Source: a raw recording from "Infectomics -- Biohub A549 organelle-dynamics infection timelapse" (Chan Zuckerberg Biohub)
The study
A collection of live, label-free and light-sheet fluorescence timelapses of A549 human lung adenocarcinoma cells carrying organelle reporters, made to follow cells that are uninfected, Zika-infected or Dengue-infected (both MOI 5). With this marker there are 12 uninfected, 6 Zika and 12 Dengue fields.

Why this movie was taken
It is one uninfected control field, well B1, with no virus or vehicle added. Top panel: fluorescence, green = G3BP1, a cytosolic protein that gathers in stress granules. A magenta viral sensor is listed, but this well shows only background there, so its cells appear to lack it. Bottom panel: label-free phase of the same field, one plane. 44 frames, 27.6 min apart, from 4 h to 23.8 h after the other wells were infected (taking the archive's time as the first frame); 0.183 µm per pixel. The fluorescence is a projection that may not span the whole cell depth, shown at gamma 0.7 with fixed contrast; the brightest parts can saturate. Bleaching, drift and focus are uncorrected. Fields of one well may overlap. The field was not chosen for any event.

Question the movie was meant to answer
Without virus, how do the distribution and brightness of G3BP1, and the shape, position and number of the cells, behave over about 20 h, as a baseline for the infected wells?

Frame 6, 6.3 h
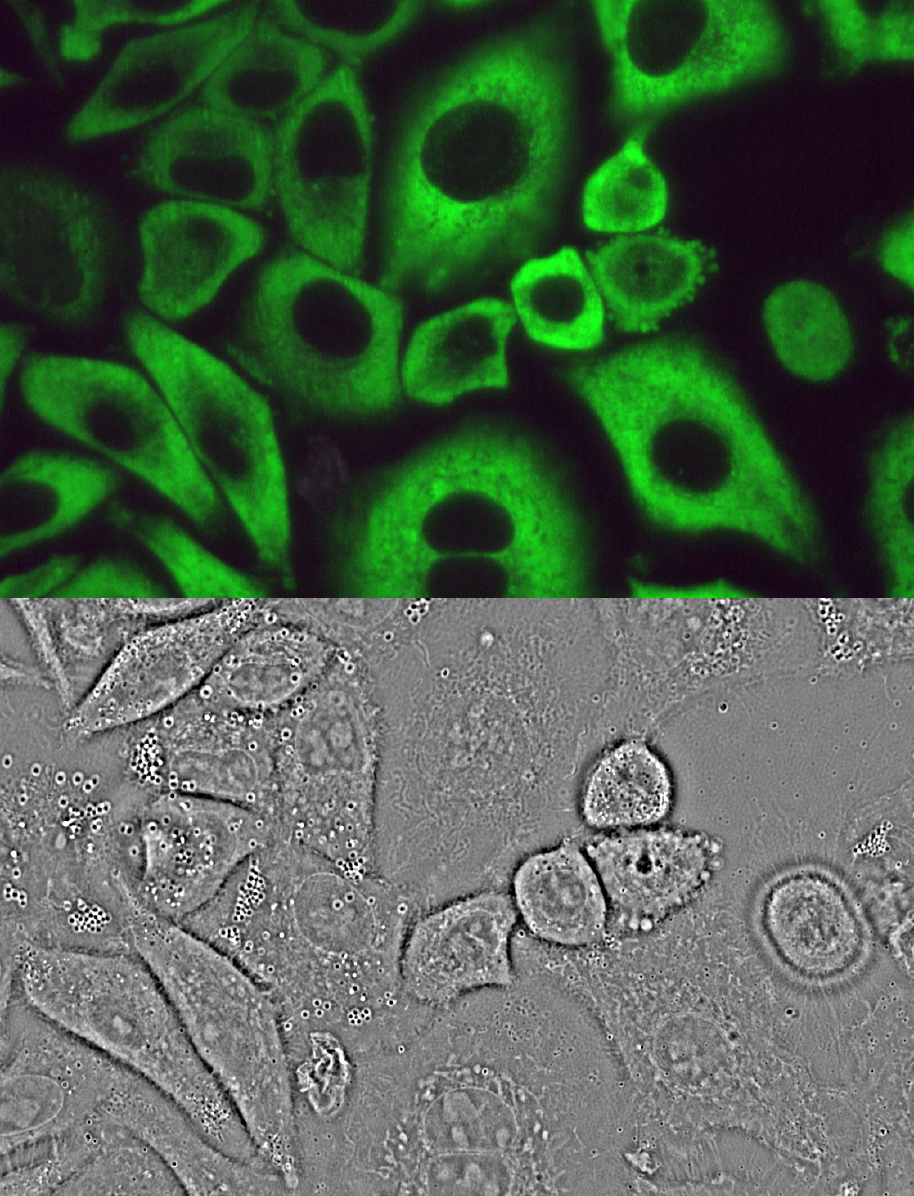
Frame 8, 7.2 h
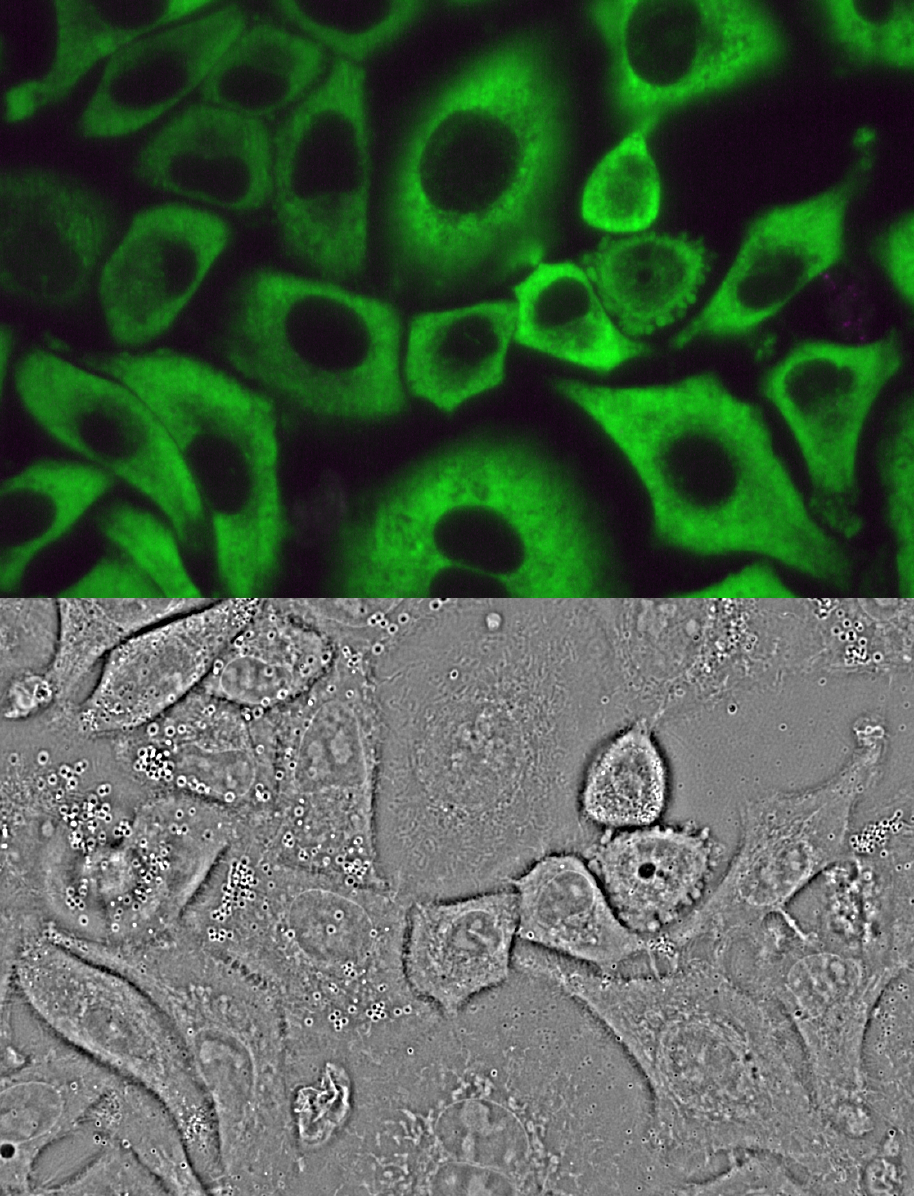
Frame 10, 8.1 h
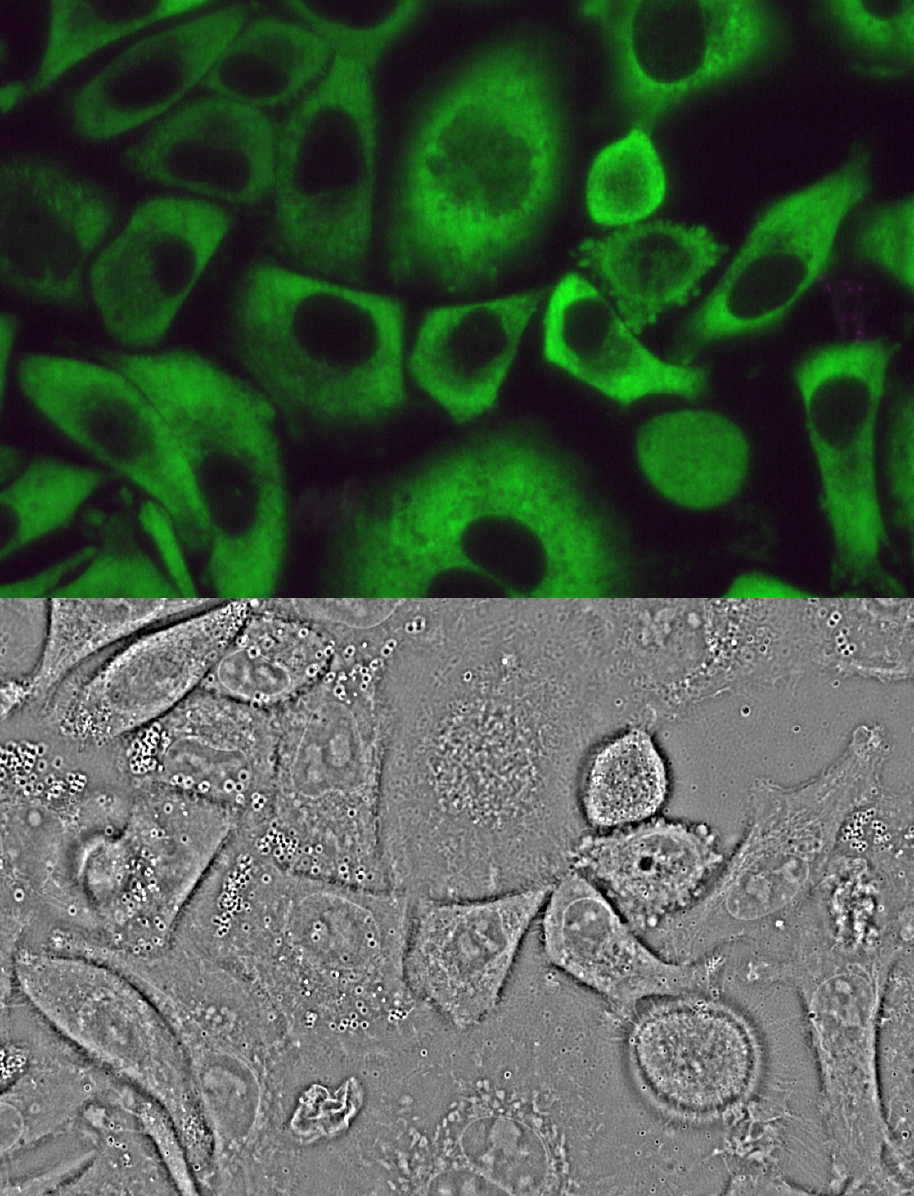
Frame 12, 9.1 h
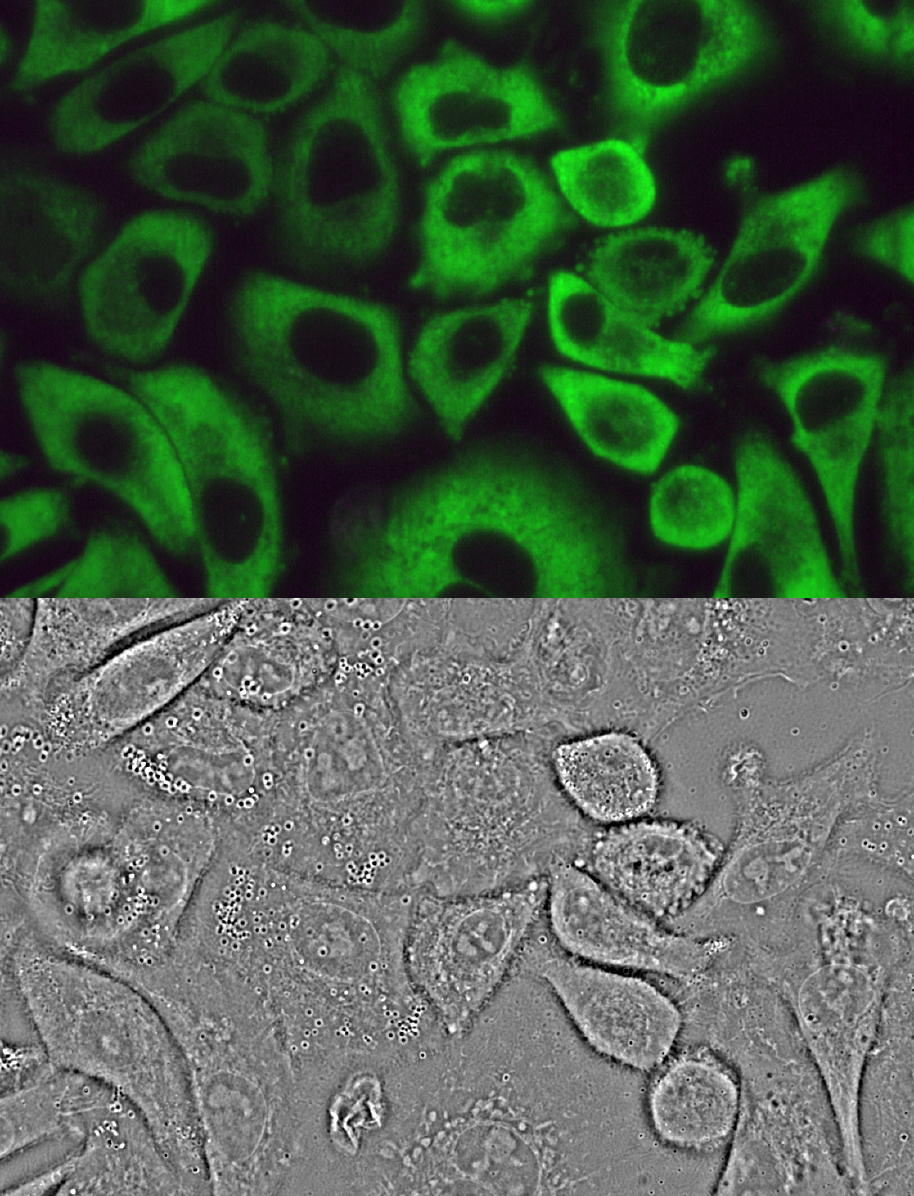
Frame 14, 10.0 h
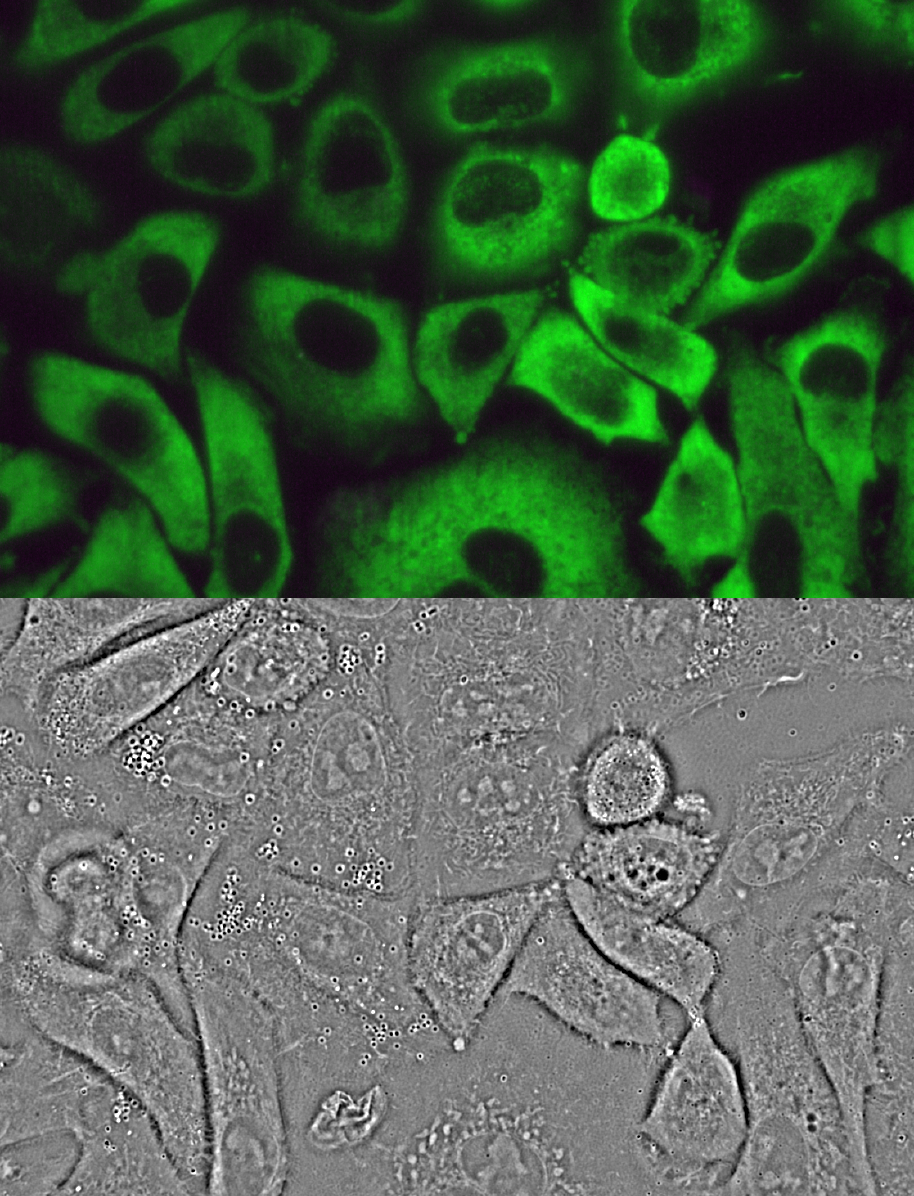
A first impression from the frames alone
G3BP1 signal dims in mitotic cells and recovers in their daughters, although a non-mitotic ball of similar shape stays bright. Seen: the right cell is bright while flat at 5.8 h, clearly dimmer and uniform as a ball at 6.3 h, and its daughters look brighter again at 6.8 h. The balls at 8.1, 12.3, 17.8, 19.2 and 22.4 h look similarly dim. The compact daughters at 9.1 h and at the lower left at 23.8 h look brighter than their mothers. The long-lived ball keeps its nuclear gap and stays among the brightest cells, so rounding alone does not cause dimming. Known: nuclear envelope breakdown dilutes a cytosolic protein into nuclear volume, and mitotic cells swell somewhat. Inference: dilution may explain the dimming, but daughters overshooting their mother would need volume loss, thickness effects, or a change in G3BP1 amount or fluorescence. Total amount was not measured.

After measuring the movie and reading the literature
Dividing cells look dimmer in G3BP1
In 14 of 15 measured divisions of uninfected cells the G3BP1 signal was lower during mitosis, typically by about a fifth, and daughters averaged their mother's level in one well but exceeded it in two divisions of another; mixing with the almost G3BP1-free nucleus is the likely but unproven cause.

The tests that would settle the cause (full-depth totals, true volumes, an inert cytosolic protein) cannot be run on these movies, and a per-cell prediction of the proposed mechanism failed. What follows is a solid observation with a likely, unproven cause.

The reader saw G3BP1 dim in dividing cells, return in daughters, and stay bright in a rounded non-dividing cell. After undoing the display gamma and correcting field-wide brightness changes, I compared each mitotic cell with its own mother's perinuclear cytoplasm. Signal was lower in 14 of 15 uninfected divisions: 12 of 13 in well B1 (median 0.81) and 2 of 2 in B4 (0.74, 0.64). Single events often overlap with the scatter of non-dividing cells; the group does not. B1 fields may share cells.

B1 daughters return to the mother's level on average: 0.99, spread 0.16, n=12. Four exceed 1.1 and three fall below 0.9. Both B4 divisions overshoot (1.2-1.8), one in a very dim cell. The two divisions the reader named as overshooting could not be measured against their mothers by the accepted method. Overshoot therefore remains open, not a rule.

Two long-lived rounded cells keep a bright rim and dark centre, so roundness alone need not remove the signal. They are not matched controls, and averaged over nucleus and rim one is only 0.49-0.82 of reference.

Interphase nuclei are almost free of G3BP1, and the gap is seen to fill in mitosis. Mixing should therefore dilute the cytoplasm. Of four cells profiled with a filling nucleus before rounding, K and P had dimmed, C had brightened, and H was unchanged from the previous frame. A B4 metaphase cell was dim without being round. An assumed 6 um nuclear thickness predicts a mean of about 0.83; the ten measured average 0.77, but the two do not correlate (r about -0.13, by hand). Giant cells barely dim. One telophase pair holds 0.80-0.95 of the mother's estimated total, depending on the outline used, so conservation is untested.

The projection could contribute: it may not span the cells, and the mother is read in a bright ring but the ball in its core. The unrounded dim cells argue against this as the whole cause.

The record says nothing about it. The nearest opened paper already states that nuclear permeabilisation and swelling may dilute cytoplasmic proteins at mitotic entry; another reports volume falling. What remains new is only this measurement for G3BP1 in A549. Its use is as a caution: dim, uniform G3BP1 in a round cell can simply mean mitosis.

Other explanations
Projection, geometry and measurement bias (about 15% as main cause): not excluded. The projection may not span the cell, so flat and round cells may be sampled at different heights; the mother is read in its bright perinuclear ring, with dim pixels dropped, while the ball is read in its core. This could lower every ball/mother ratio. Against it as sole cause: K f22, P f35 and Q dim without being round, and two non-mitotic balls keep a bright rim. Those two are long-lived cells, not a matched flat-to-round control. Averaging would make thick cells brighter, opposite to the dip, but the projection type is not stated.

Illumination change, bleaching or display: large but shared by the field; the dip survives normalisation, gamma was undone, and saturation is at most 0.15% of pixels in sampled frames. About 2%.

Mitotic swelling: probably adds to mixing; not separable here.

G3BP1 loss and resynthesis, or a fluorescence change (about 5%): not excluded, since total signal was not measured.

Daughter overshoot through thickness, volume loss or synthesis: open, given 6 of 14 divisions above 1.1.

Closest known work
Nearest opened: PMC7423972 (review, passages read). It says volume rises 10-30% from prophase to prometaphase and that nuclear permeabilisation plus water entry may dilute cytoplasmic proteins, citing Mchedlishvili 2018 (not opened). Same mechanism; the passages do not concern G3BP1 or A549. Left as new: only the measured dip for this reporter in this line.

PMC9090323 (passages read): cites 10-20% mitotic swelling, recovering in anaphase; L1210 suspension cells; dry mass and water, not one cytosolic protein.

PMC2198941 (passages read): opposite result, volume falls to metaphase in adherent BSC1 cells; notes cytosolic concentration might change.

PMC8097338 (search result only): DYRK3 and stress-granule disassembly; abstract gives no mitotic dimming.

Searches for G3BP1 with mitosis returned no report of this dip.

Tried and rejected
Ray percentiles around hand-placed centres gave ball/mother ratios of 0.50-1.51 with median 0.82, E, F and J above 1, and last daughters mean 0.94, SD 0.38. Rejected because rays barely cleared large nuclei and some centres were off; replaced by segmented rings checked by overlay. Automatic ball detection missed divisions and found false objects. Leaked masks: E ball in a check (core patch used), long-lived ball in a check (rays used), one B telophase cell in a check (a check area used). Some daughters could not be segmented, so several means rest on one daughter. The B4 magenta sensor is nuclear, perinuclear and punctate, so it cannot be the inert control.

